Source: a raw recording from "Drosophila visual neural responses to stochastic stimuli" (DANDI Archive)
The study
The authors alter ion channel expression in single cell types of the fly's motion-detection circuit and ask how the timing of excitatory and inhibitory inputs sets the speed tuning of the direction-selective neurons T4 (light edges) and T5 (dark edges).

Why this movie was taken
It is one of many recordings, from manipulated and control flies shown visual stimuli. This living female, labelled T4T5_GC6f_Tm3, is by that label a genetic control: Tm3 driver, no manipulation. T4 and T5 in the optic lobe express GCaMP6f (brighter when calcium rises); two-photon, 930 nm. Left panel: fluorescence, fixed contrast. Right panel: dF/F against each pixel's 25th percentile in this clip, -40.3% (black) to +521.8% (white), dim pixels damped. The clip covers 0 to 59.69 s, the first 780 of 12762 raw frames, 4 averaged per frame (about 0.31 s; assumes 13 Hz, although the series header says 3 Hz), with 1 px smoothing. The stored frames appear already motion-corrected, so black margins and jumps can occur; two shifted raw frames were moved back. Bleaching is uncorrected. Stripes or uniform flicker are probably stray stimulus light. Stimulus identity and times, scale and orientation are not recorded.

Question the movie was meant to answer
When, where and how strongly does T4/T5 calcium change during visual stimulation in this control fly?

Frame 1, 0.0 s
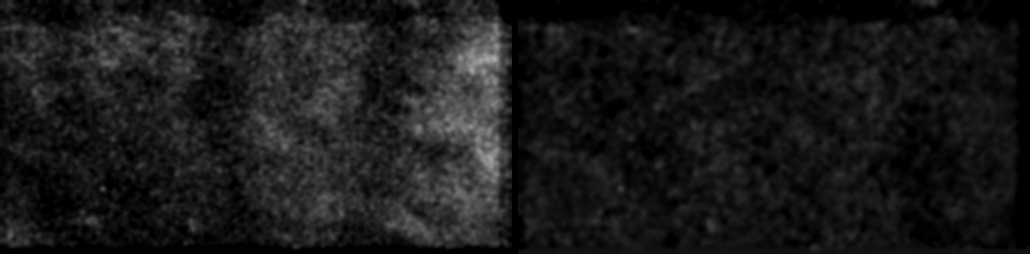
T4 and T5 neurons in this fly appear to be near their resting calcium level: GCaMP6f outlines broad, diffuse bands of neuropil separated by dimmer gaps, while dF/F is low and grainy, with no coherent patch of activity. The brightest band, along one border of the imaged area, where the tissue continues out of view, barely stands out in dF/F, so it probably holds more indicator or more labelled processes rather than more active cells. Single axons and dendrites cannot be resolved. The bands could be lobula plate layers or separate T4/T5 neuropils, but the frame does not settle which.

From other work, T4 dendrites in the medulla combine excitation from Mi1 and Tm3 with inhibition from cells such as Mi4, Mi9 and CT1; T5 dendrites in the lobula read Tm1, Tm2, Tm4, Tm9 and CT1 [PMC6338461]. The offset in place and timing between these inputs makes each cell prefer one direction of motion. Four subtypes send axons to four lobula plate layers, one per cardinal direction [PMC5582866].

The study shifts input timing by altering ion channels in single cell types, then asks how speed tuning changes. This Tm3-driver control should show the unaltered circuit: motion in a preferred direction should raise calcium in the matching subtype's processes.

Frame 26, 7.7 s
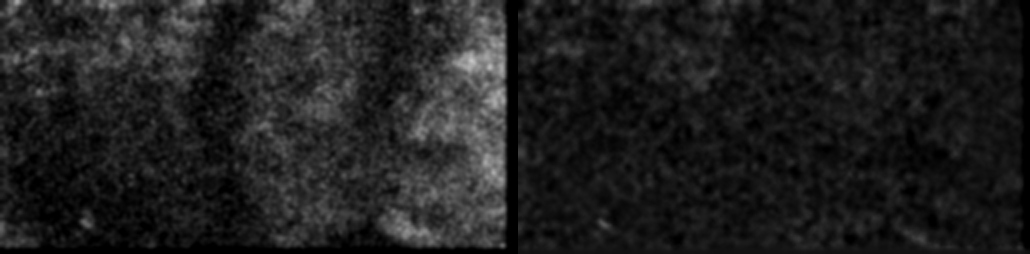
T4 and T5 remain close to resting calcium over these 7.7 s. The GCaMP6f-filled neuropil bands and the dim gaps between them keep their layout, and no band or patch shows a sustained rise in dF/F. Stronger grain in the first 1.5 s, mostly in the dimmest band, comes while the tissue is shifting by a pixel or more, so it is not good evidence of a response. A tiny spot in the dimmest band flickers without spreading, and a faint haze near the gap beside that band at 7.7 s is too weak to call activity.

The quiet fits what is known from other work: T4/T5 cells signal motion mainly in their preferred direction [PMC6338461], so calcium should stay low without it. The background light supports this reading. It is steady until about 6.5 s and then starts to rise in neuropil and unlabelled gaps alike, as stray stimulus light would if a dark, unchanging screen had just begun to brighten. The fly was therefore probably seeing a static screen for most of this interval.

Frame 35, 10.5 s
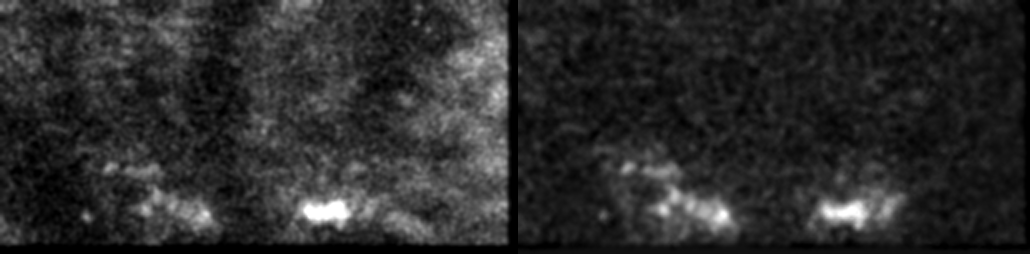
A local group of T4/T5 processes has left rest, in the first clear calcium response of the clip. Two separate patches near the same border of the imaged area, one in the dimmest band beside the gap and one at the base of the middle band, appear by 8.6–8.9 s. They stay in place for more than a second, the middle one dipping at 9.8 s, and then strengthen sharply by 10.5 s. The middle one now reaches the top of the dF/F range, while the other adds a second strand of bright spots farther from the gap. Elsewhere only a faint, stationary strand on the far side of the dimmest band is raised, which argues against a whole-tissue shift.

The background light has kept rising since about 7 s, by a similar amount in labelled neuropil and in the gaps, so it is probably stray light from a brightening screen rather than calcium. T4 cells respond to brightness increments and T5 cells to decrements [PMC5582866], so these are probably T4 processes. Because these neuropils map visual space, a light edge has probably reached one part of the visual field. Subtype and direction remain unknown.

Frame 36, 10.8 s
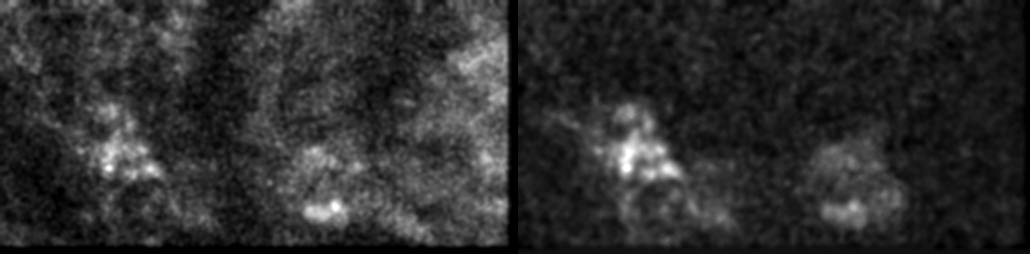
T4/T5 activity is now passing from one set of processes to the next, rather than simply building. In the dimmest band, the strand nearest the border of the imaged area loses much of its calcium signal within 0.3 s, while a compact cluster of bright spots lights up deeper along the band and farther from the gap. In the middle band, the intense spot at the base weakens but stays in place, and a fainter, broader area rises around it and deeper in. The persistent base spot and stable neuropil bands argue against a tissue shift.

In a retinotopic map, this handover is what a moving edge should produce: columns just reached by it are excited as those behind fall silent, with GCaMP6f decaying quickly enough to show it. The activity shifts by about 15% of the imaged depth in this step. Both patches advance away from the same border, so they probably map the same strip of visual space. One step cannot establish direction preference or subtype.

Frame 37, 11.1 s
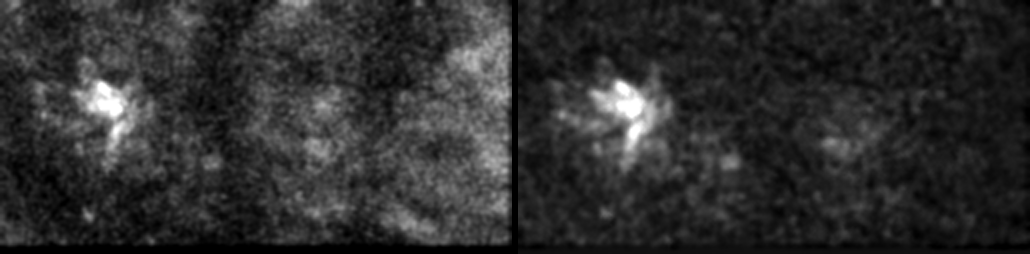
The wave of T4/T5 activity takes a second step in the same direction, which strengthens the case for a sweep across the retinotopic map. In the half of the dimmest band away from the gap, the spots that were strongest 0.3 s ago have mostly lost their calcium signal. A group deeper in the band, only faintly active at 10.8 s, is now the intense core. Short branches radiate from it, and a tapering strand trails back toward the earlier site, probably arbors of a few neighbouring cells. A separate small spot lights up level with the trailing part, at the edge of the gap; it could be a single varicosity or neurite outside the main group.

In the middle band, the base spot has gone silent and only a weak patch remains deeper in. Both sites therefore advance away from the starting border, but the middle band fades as the other intensifies. If the same edge drives both, they probably differ in subtype or in the compartment being imaged. Stationary, quiet neuropil elsewhere argues against tissue movement.

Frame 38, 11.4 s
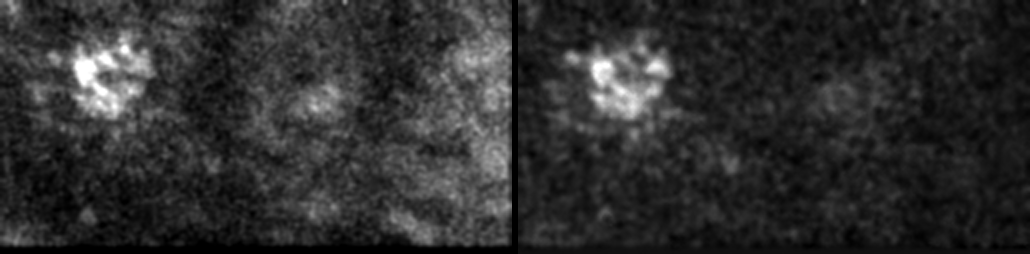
The wave of T4/T5 activity takes a third step in the same direction, now spread across more processes, none quite as intense. In the half of the dimmest band away from the gap, the trailing strand has lost its calcium signal, and the dense core of 11.1 s has dimmed to part of a lower arc. Farther along, new hot spots light up on both sides of a dim centre, making a broken ring. These spots are probably varicosities or arbor branches of several neighbouring cells; the quiet centre could hold cells of other subtypes, unlabelled processes or simply less active ones.

In the middle band the patch also shifts deeper and stays roughly level with the main front, weaker but clear of the noise. That supports one moving stimulus driving both sites, with unequal strength. Each step hands over within about 0.3 s, so a given group is driven only briefly, as a passing edge would do. Direction preference still cannot be read.

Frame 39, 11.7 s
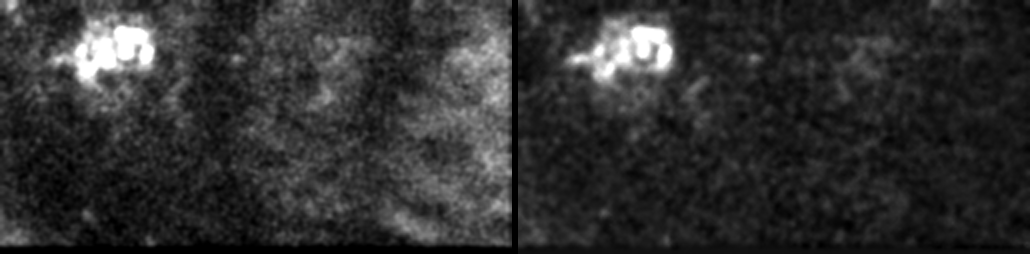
The wave of T4/T5 activity takes a fourth step in the same direction and reaches its strongest calcium signal so far. In the half of the dimmest band away from the gap, the lower arc of the broken ring has fallen nearly silent, while processes farther along, only moderately active or quiet at 11.4 s, now drive dF/F to the top of its range. The most intense cluster lies on the ring's gap-facing side. From the opposite side, a thin strand reaches outward, where there was only an isolated spot before, so a neurite or row of varicosities has probably joined in.

The surge probably means the edge is now exciting more of these cells, or cells with more processes in this plane; stimulus contrast could also matter. Clipping hides how strongly individual processes differ. In the middle band, the faint patch again shifts the same way while staying weak. This supports a shared retinotopic sweep, with different drive or compartments at the two sites.

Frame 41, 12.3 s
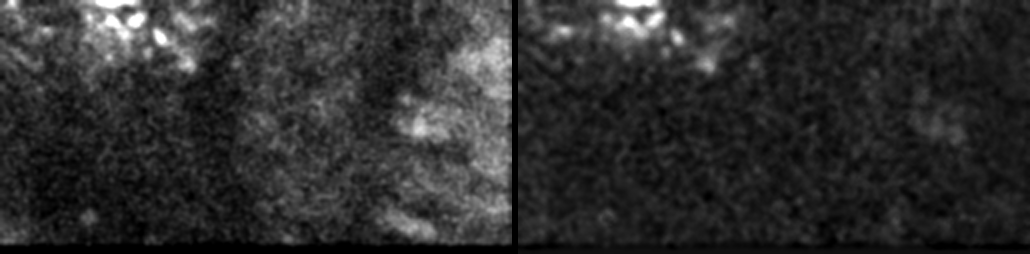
The wave of T4/T5 activity takes a fifth step, peaks at 12.0 s and by 12.3 s is leaving the imaged area on the side opposite where it began. At 12.0 s even more processes than before reach the top of the dF/F range, and the strong core touches the border. By 12.3 s the processes that peaked at 11.7 s have mostly lost their calcium signal, and only part of the core and a few separate spots remain. The decline therefore need not mean weaker drive: the active columns are probably passing out of view. From 10.5 s the front has covered about half the imaged depth per second.

By 12.3 s, moderately active spots also appear on the gap side, slightly behind the core. They may be arbors of neighbouring cells or another layer reached later, so the front is not a simple line. The middle band's patch keeps pace until 12.0 s and then fades into noise. In the brightest band, a weak patch rises partway along its length, out of step with the main front. It could reflect a different subtype or another part of the stimulus.

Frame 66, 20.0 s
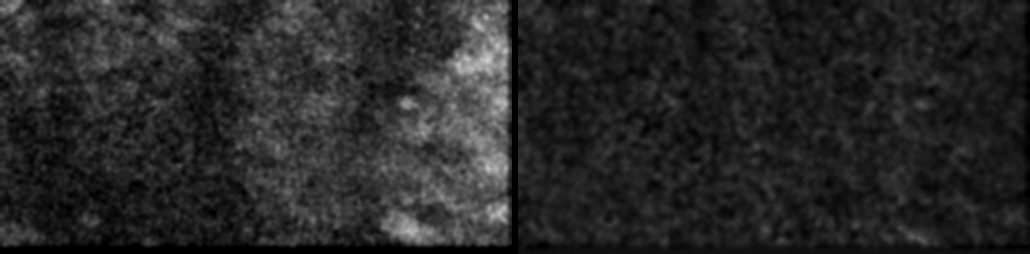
T4 and T5 return to resting calcium by about 13.2 s and stay there through 20.0 s. The last strong signal, at the border, is still bright at 12.6 s and almost gone at 12.9 s, so calcium was cleared, and GCaMP6f unbound it, within roughly half a second, as expected once excitation ends. The processes that saturated dF/F are back to dim, diffuse neuropil with no lingering glow. The whole response lasted roughly 4 s, whereas each responding site was active for about 0.3–0.9 s.

The weak patch in the brightest band persists to 12.9 s and then fades, so it was transient and gives no good evidence for a second subtype. A small spot there at 20.0 s is too faint to call a response.

The background light levels off high after the wave and stays there, equally in neuropil and gaps. The screen was therefore probably left bright and static behind the light edge, and T4/T5 cells, which need motion, fall silent although the light stays on.

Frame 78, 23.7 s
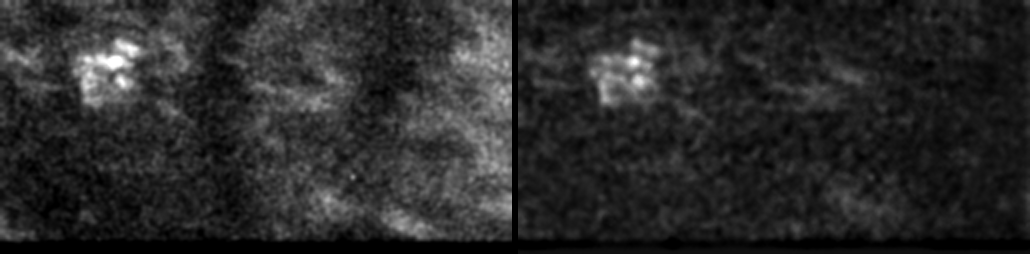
A second wave of T4/T5 activity has begun, following the same route as the first. The cells rest through 22.2 s; at 22.5 s two groups of processes by the same border show raised calcium: one in the dimmest band and one at the base of the middle band. In the dimmest band the active cluster moves deeper and away from the gap, leaving its starting site quiet by 23.4 s, and by 23.7 s it is a stronger group of spots, probably varicosities or arbors. The middle band's activity advances level with it, about as strongly at 23.4 s, then weakens to faint strands, with a weak patch lingering near its base.

The front covers about half the imaged depth per second, as in the first wave, so the edge probably moves at a similar speed; only the stationary glow before the first wave is missing. This time the background light has been falling since about 20 s, so a dark edge is probably crossing the bright screen and driving T5. In other work T4 and T5 axons with the same preferred direction share a lobula plate layer [PMC5582866]; a strip that follows both edge types fits such a layer better than T4 or T5 dendrites alone.

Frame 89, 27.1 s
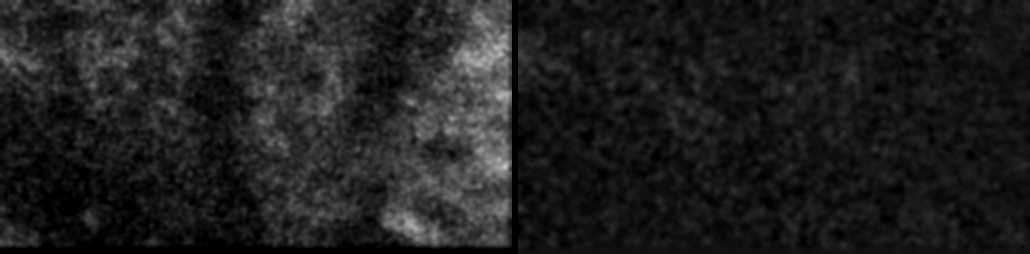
The second wave of T4/T5 activity leaves the imaged columns, but some processes stay active in place for another two seconds. The cluster in the dimmest band is still strong at 24.0 s, loses most of its signal by 24.6 s, and the front exits at the border the first wave left by. The crossing took about 2 s at roughly the first wave's pace.

From 24.9 to 26.8 s, weaker spots and strands remain raised without advancing: in the dimmest band, in the middle band, and in a strand on the dimmest band's far side. The tissue hardly moves sideways from 25.5 to 26.5 s, so a lateral shift cannot explain them, though a small focus change could contribute. All are near rest by 27.1 s, as the background light reaches its low level. Nothing like this followed the first wave, when the screen had brightened. Residual drive to T5 from the continuing darkening is one possibility; slow calcium clearance is less likely, since the cells cleared much faster before.

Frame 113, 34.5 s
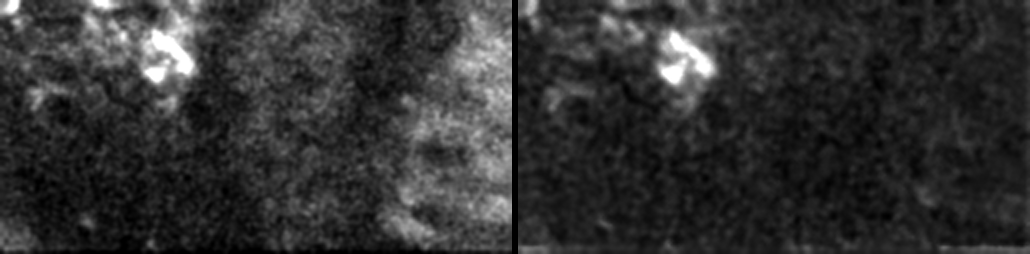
A third wave of T4/T5 activity enters from the opposite border, almost entirely in the dimmest band. The cells rest until about 31.4 s, apart from faint, brief signals in the far-side strand near 28.3–29.2 s. The background light then starts rising again, so another light edge has probably started across the screen. From 31.7 to 33.2 s, weak signal outlines a ring and short strands on the side of the band away from the gap without advancing. At 33.8 s intense spots appear beside the gap at the border where the first two waves left. By 34.5 s they have become a compact branched cluster about a quarter of the way in, at the top of the dF/F range, probably arbors or varicosities of a few neighbouring columns.

The activity therefore moves opposite to the first two waves, and along a strip closer to the gap than theirs. An edge moving the other way is the likeliest cause, with a different set of cells responding. The middle band shows only weak haze at 33.2 s and little since. Small tissue shifts may add to the faint early streaks, but cannot explain the intense, advancing cluster.

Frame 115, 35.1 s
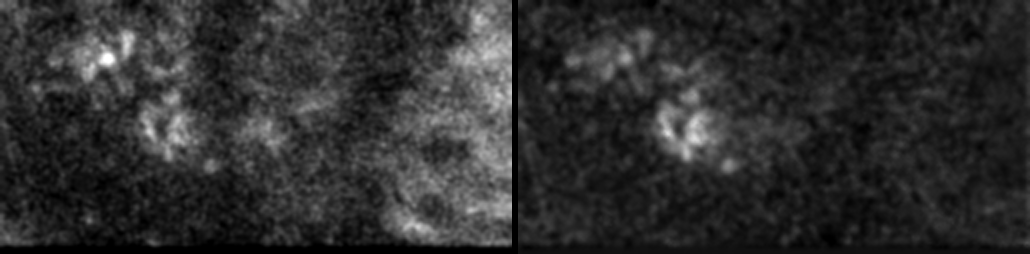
T4/T5 activity in the dimmest band keeps travelling away from the border where the first two waves exited, so the third wave reverses their route. The branched cluster that saturated dF/F at 34.5 s has broken into separate spots by 34.8 s, some still at the top of the range, while processes farther along light up. By 35.1 s its original site is nearly quiet and a moderately active ring of probable arbors, with a separate spot ahead, carries the signal. The brightest band stays in place, so tissue movement cannot explain this.

This wave runs along the strip beside the gap, whereas the first two ran mainly along the neighbouring strip farther from it. Adjacent strips with opposite preferred directions are what adjacent lobula plate layers would show: in other work, layers 1 and 2 prefer front-to-back and back-to-front motion, and layers 3 and 4 prefer up and down [PMC5582866]. A second group in the far strip lags and stays weaker, as a poorly driven opposite subtype might. A faint patch in the middle band, level with the ring, suggests that this band responds weakly too.

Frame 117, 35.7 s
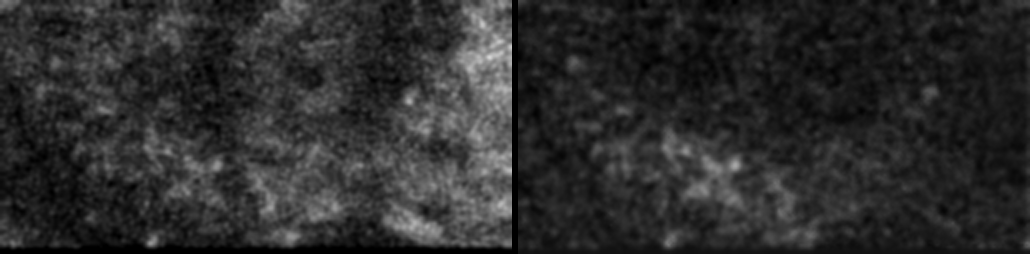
The third T4/T5 sweep continues toward the border where the first two waves began. In the dimmest band, the ring of arbors is reduced to its leading part by 35.4 s, while the separate spot ahead of it, moderately active at 35.1 s, reaches the top of the dF/F range. By 35.7 s both have dimmed and weaker activity is spread across many processes farther on. The spot rises and falls in place within about 0.6 s, as expected if one varicosity or arbor branch is driven only while the edge crosses its receptive field.

That spot, at the edge of the gap, also lit up in the first wave, at 11.1 s, but reached less than half as high. It therefore seems to favour this direction without ignoring the other, or it holds processes of both kinds.

The middle band's weak activity advances roughly level with this front, supporting a shared stimulus. The lagging group away from the gap largely falls silent, and faint strands appear farther along that side by 35.7 s. The weaker, wider front could mean declining drive or fewer responsive processes in this plane.

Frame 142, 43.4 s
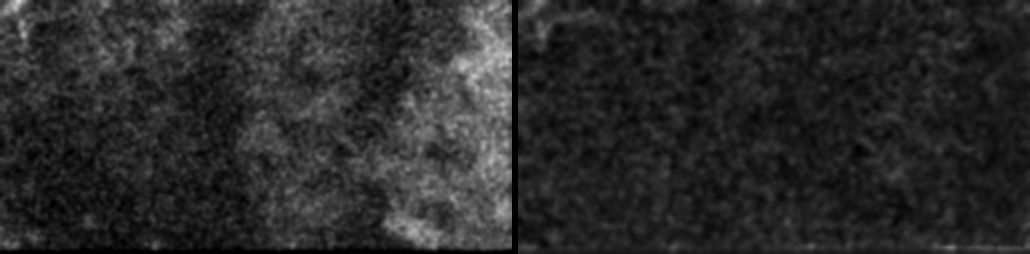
The third T4/T5 sweep completes its route and the cells return to resting calcium. At 36.0–36.3 s the front reaches the bases of both bands, where the first two waves began, and the middle band's base gives its strongest response of this wave. One weak patch remains in the dimmest band at 36.9 s, and by 37.5 s both bands are quiet. The sweep crossed the imaged columns in about 2.5 s, close to half the imaged depth per second. That matches the first two waves, so edges in both directions probably moved at a similar speed.

The cells then stay near rest through 42.8 s while the background light holds steady and high. The light edge has probably left a bright, static screen, as after the first wave, and again no activity lingers in place.

At 43.4 s a short curved strand in the dimmest band, at its far corner away from the gap, shows raised calcium signal. It could be a neurite of a new response, but a small tissue shift at the border could look the same.

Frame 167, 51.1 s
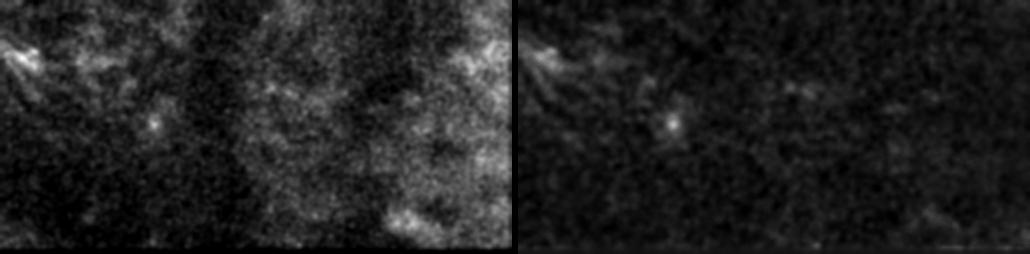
A fourth wave of T4/T5 activity crosses the imaged columns along the third wave's reversed route, now with the middle band clearly recruited. The far-corner strand is gone by 44.0 s, so it did not start this response. At 45.8 s signal rises along the border where the first two waves exited. At 46.2–46.5 s both bands hold intense clusters there, and at 47.4 s the front is halfway across, with a saturating spot beside the gap. It reaches the bases at 48.0 s, at about half the imaged depth per second in the dimmest band. Again the strip beside the gap leads and the far strip responds little. The background light falls from about 44 to 50 s, so this was probably a dark edge driving T5 cells that share the third wave's preferred direction.

The middle band's base stays weakly active to about 49.2 s. From 49.5 s, the spot at the 47.4 s site, strands in the dimmest band's far side and a patch in the middle band are raised without advancing, much as after the second wave. Both cases follow probable dark edges, so a lasting T5 response to darkening is possible; a small focus change could also contribute.

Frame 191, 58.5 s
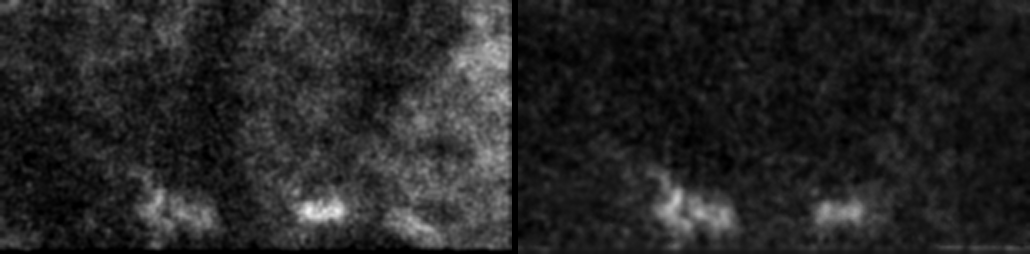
A new wave of T4/T5 activity is starting. By 58.5 s, raised calcium marks a branched group of processes in the dimmest band beside the gap and a compact cluster at the base of the middle band, close to where the first two waves began. The first weak signal appears there at 57.5 s and grows in place for about a second, as before the first wave. The background light has been rising again since about 55.5 s, so a light edge is probably entering the same strip of visual space, although its direction is not yet visible.

Before this, the spot beside the gap stayed raised in place through 54.5 s, gone by 54.8 s, while the far-side strands faded gradually by about 54.2 s and a weak patch in the middle band showed mainly at 53.5–53.8 s. The tissue hardly moves sideways for most of this time and the sites fade separately, so slow or stationary local drive is likelier than a tissue shift, although a focus change remains possible. The screen was probably dark and static by then, so a moving edge cannot easily explain the persistence. The cells are near rest at 55.1–55.4 s, with only a faint spot on the far side at 56.6 s.

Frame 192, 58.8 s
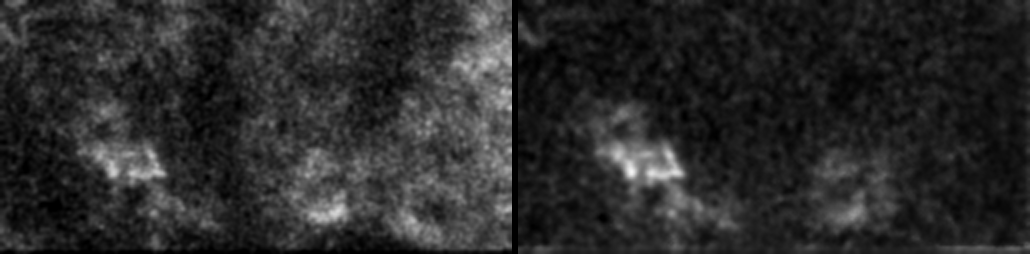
The new wave of T4/T5 activity is now sweeping the same way as the first two, which settles the direction left open at 58.5 s. In the dimmest band, the branched group near the starting border keeps only a weak trailing strand of calcium signal. Processes deeper in and farther from the gap, quiet or faint 0.3 s ago, form a stronger broken outline of spots and short strands, probably varicosities or arbors of neighbouring columns. Fainter activity just ahead suggests that the next columns are already being recruited. The wave is thus moving into the strip that favoured this direction before.

In the middle band the base cluster weakens but persists while a faint, broader area rises deeper in, repeating the unequal pairing of the earlier waves. The front covers about 16% of the imaged depth in this step, the same as the first wave's opening step, so there is no sign of a different edge speed.

The far strip's responses to both light and dark edges moving this way, and its weakness in the reversed waves, point to direction rather than brightness as what selects it.

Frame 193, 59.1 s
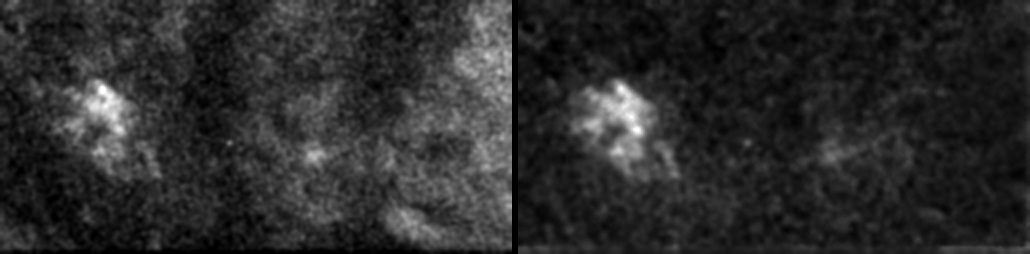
The wave of T4/T5 activity takes another step in the same direction, and its calcium signal spreads to new processes. In the dimmest band, the processes just ahead of the front, only faintly active at 58.8 s, are now the core, with several intense spots that are probably varicosities or arbor branches of newly driven columns. The broken outline behind them has largely fallen silent, and so has the strand trailing toward the starting border. One short gap-side strand stays in place but dims, showing decay within fixed processes rather than tissue movement.

In the middle band, the base cluster loses its signal and a weak patch with a thin strand appears deeper in, so both sites again advance together with unequal strength.

The front covers about 18% of the imaged depth in 0.3 s, as the first wave did in its second step. Two matching steps suggest that the same edge speed is being repeated.

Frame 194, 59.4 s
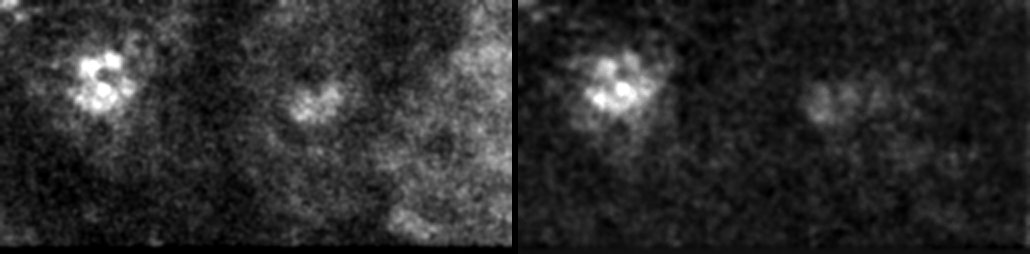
The wave of T4/T5 activity takes a third step in the same direction, and the middle band now joins it more strongly. In the dimmest band, a spot at the leading edge of the 59.1 s front stays in place and rises to the top of the dF/F range. A ring of spots forms around and ahead of it, while the processes behind and the gap-side strand fall nearly silent. Fixed varicosities or arbor branches are therefore probably being switched on and off as the edge crosses their receptive fields.

In the middle band, the weak patch gives way to a broader, brighter cluster deeper in, roughly level with the main front. The second wave also lit this band near this depth, at 23.4 s, while the first did so more weakly. The imbalance between the sites is therefore not fixed; the edge's path or contrast may differ, or the plane may catch different processes.

The front covers about 14% of the imaged depth, close to the first wave's third step. A faint far-corner signal appears alongside a slight tissue shift, so it is probably not a response.

